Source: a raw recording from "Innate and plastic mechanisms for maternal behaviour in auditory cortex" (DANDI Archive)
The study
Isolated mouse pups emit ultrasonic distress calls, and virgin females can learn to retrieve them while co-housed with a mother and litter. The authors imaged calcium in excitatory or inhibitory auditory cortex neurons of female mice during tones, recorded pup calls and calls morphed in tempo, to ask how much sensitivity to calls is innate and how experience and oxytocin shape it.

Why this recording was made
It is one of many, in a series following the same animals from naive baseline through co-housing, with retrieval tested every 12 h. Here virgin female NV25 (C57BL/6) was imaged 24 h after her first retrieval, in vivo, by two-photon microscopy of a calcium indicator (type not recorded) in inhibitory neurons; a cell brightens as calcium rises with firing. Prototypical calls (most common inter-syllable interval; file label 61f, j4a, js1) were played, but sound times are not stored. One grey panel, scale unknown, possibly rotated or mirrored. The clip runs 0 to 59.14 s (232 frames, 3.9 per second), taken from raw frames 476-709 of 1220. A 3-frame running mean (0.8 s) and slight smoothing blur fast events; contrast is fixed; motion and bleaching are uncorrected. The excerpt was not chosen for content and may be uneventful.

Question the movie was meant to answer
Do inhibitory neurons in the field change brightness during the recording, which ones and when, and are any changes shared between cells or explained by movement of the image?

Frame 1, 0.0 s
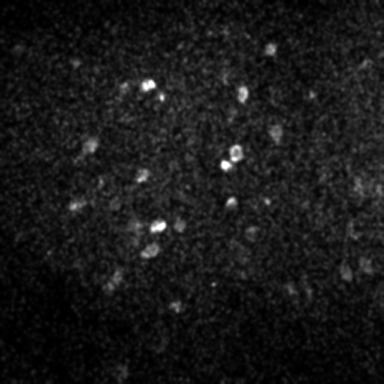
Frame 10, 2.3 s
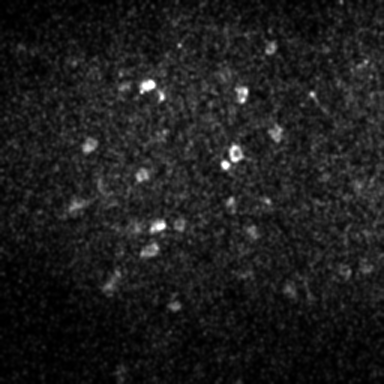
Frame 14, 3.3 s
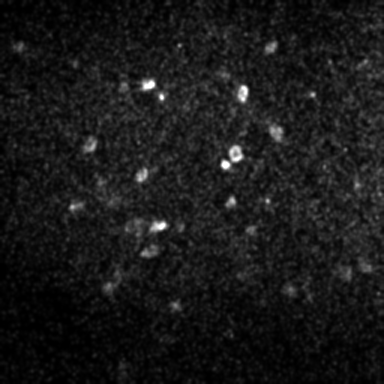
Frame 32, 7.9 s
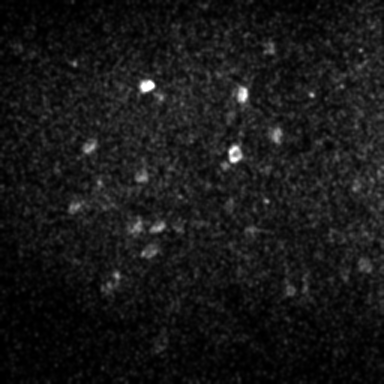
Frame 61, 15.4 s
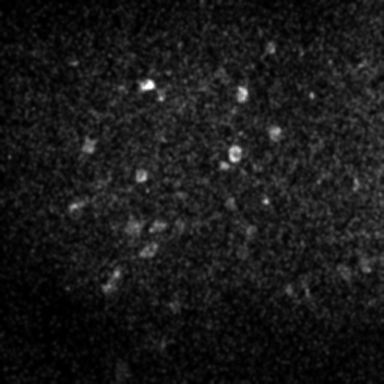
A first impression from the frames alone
The compact neighbour's slow bright episodes bracket all four strong neuropil events. The notes treat this cell's fades as depth motion, but its timing has structure. It is bright or brightening at each strong shared rise (about 2.4, 19.5, 33.1 and 52 s). It then fades (by 5.6-7 s, 24.1 s, 39.2 s and 56.8-57.6 s), so the troughs lie roughly 16-17 s apart. The 19.5 s episode starts earlier, at 15.4-17.4 s, and the cell is then already on a plateau when the neuropil rises, so it does not simply follow the neuropil. An extra episode at 41.7-45.1 s begins with a weak neuropil swell, and a brief recovery near 10.5 s also falls with one. Inference: this inhibitory cell may have a slow excitability or state-dependent calcium cycle that favours network events. A slow depth cycle could instead modulate both the cell and the neuropil, in which case some shared rises are partly optical. Either answer changes how the movie is read. Only about four cycles exist, and partial recoveries near 10.5 and 13 s weaken any claim of periodicity.

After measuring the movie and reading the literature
Slow inhibitory-cell brightening did not predict network events
One small inhibitory neuron was bright during all four strong field-wide brightenings in this minute, but in a second recording of the same field it was above its middle brightness at only one of the four strongest, so the match is not a stable rule, and image depth was never measured.

Two tests come first. The depth test this claim needs (z-stack or calcium-independent label) cannot be run, and the repeat test came out against the claim.

The reader proposed that a small inhibitory neuron beside the ring-shaped cell has a slow bright-dim cycle that favours field-wide neuropil events. The timing in this clip is real. At four of four strong neuropil peaks (2.3, 19.5, 33.3, 52.0 s) the cell is at its 77th to 97th percentile, unmatched in 216 circular shifts. The events were picked after looking, and significance fades as smaller peaks are added (p=0.09 for eight). The cell clearly leads once in four, and on average trails by about 1.5 s. The 16-17 s cycle is indistinguishable from red noise over all periods (p=0.21).

rec_15980800 shows the same field and cell. A bright spell runs from about 18 to 42 s, yet at the four largest neuropil events the cell is at percentiles 54, 9, 47 and 41, with r=-0.04. The measurement could have found a link: 15 of 33 cells there correlate with neuropil above 0.3. This meets the reader's own refutation criterion, within one further minute of one mouse.

The cell does share its slow spells with others. Its seven closest partners of 32 are the same in both recordings, even after regressing out image shift. But one long spell carries most of that: in sub-windows of rec_15980800 only one to four of seven remain. Two partners, (231,201) and (180,228), stay clearly positive in every window. The eight-cell mean follows neuropil in the main movie (r=0.61) but not in the other (r=0.18, p=0.38).

I infer shared calcium state, resembling the type-specific co-fluctuation of interneurons in visual cortex (PMC9279161). Depth movement is nearly as likely. It too would bind the same cells twice; in rec_15980800 the ring and two other cells dim as this one brightens, and shift explains 39% of its variance. Against depth, 26 of 35 structures change little in the main movie, 22 of 25 non-group cells change little in the second, and one partner follows by seconds. The texture test is too weak to settle it.

Data handling matters. A single unregistered plane can turn depth into brightness. The 59 s excerpt from 312 s supplies only four events and makes coincidence easy. The three-frame mean blurs onsets by about 0.8 s, which cannot create the multi-second spells, and the display ceiling clips peak heights. Sound times are missing, and the source paper could not be opened.

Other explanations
1. Slow depth movement (about 35%).
For: no motion correction; the same cells would covary in both recordings, with opposite signs elsewhere; in rec_15980800, 3 of 25 non-group cells fall while the compact cell is bright, including the touching ring (0.78; others 0.67 and 0.64); shift terms remove 39% of its variance there; the spell starts near a lateral jerk at 17 s; (180,228) looks more filled when bright.
Against: 22 of 25 non-group cells stay within 0.84-1.18 in 800; in the main movie the ring is unchanged and soma-free texture is no less alike between bright and dim times (partial r=-0.02, p=0.5); (161,226) follows the compact cell by 1.5 and 4.1 s. The texture test barely saw the known 44 s shift, so its null is weak.

2. Cell excitability favours neuropil events (about 5%). For: 4 of 4 here, and one early rise. Against: average lag reversed; absent in rec_15980800.

3. A loose shared state linking the group and neuropil, present only at times. The eight-cell mean correlates with neuropil in the main movie (r=0.61, 0 of 216 shifts) but not in 800 (r=0.18, p=0.38). This is a variant of the preferred account.

4. Shared response to calls (about 10%). Untestable: sound times are not stored.

5. Neuropil bleed: unlikely as main cause; the cell changes by about 650 units, local neuropil by about 50.

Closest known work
PMC9279161 (Bugeon 2022; passages read), the nearest: V1 inhibitory cells of the same subclass or type are more correlated in spontaneous activity, types at opposite ends of one transcriptomic axis are negatively correlated, and modulation follows brain state. Same: subsets of interneurons co-fluctuate, others oppose. Differs: V1, identified types, behaviour and z-stack recorded. Left as new: only an unidentified example in auditory cortex of one co-housed virgin.

PMC6557841 (passages read): neuron-network coupling differs between and within interneuron classes in V1. Same: some cells follow the network. Differs: identified classes, electrophysiology.

PMC5519560 (passages read): V1 neuropil is coherent over at least 200 µm while cells are weakly correlated. Same: a field-wide neuropil signal single cells need not follow. Differs: visual stimuli.

PMC8387235 (passages read): call responses in co-housed virgins' auditory cortex; no slow interneuron states in the passages read.

PMC9518861 (not opened, abstract only): two-channel correction of motion artefacts, the control missing here.

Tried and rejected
- Periodicity against AR(1): not supported over all periods.
- Whole-field components predicting the cell (R2 0.47-0.60 at 0-43 s): include co-active somata, so not a depth measure.
- Soma-free texture components: R2 -0.45 to 0.24 and unable to predict lateral shift.
- Texture similarity of bright and dim epochs: null but weakly sensitive.
- Whole-matrix repeat between the two movies (r=0.45, 0 of 2000 permutations): real, but equally expected from depth.
- Eight-cell group as a fixed set: membership breaks down in sub-windows, so narrowed to three cells.
- The idea that the group is largely separate from neuropil: contradicted in the main movie (r=0.61).
- Fast versus slow correlation: photon noise confounds it.
- Dim-state centroid shift of 1-2 px: probably ring bleed.

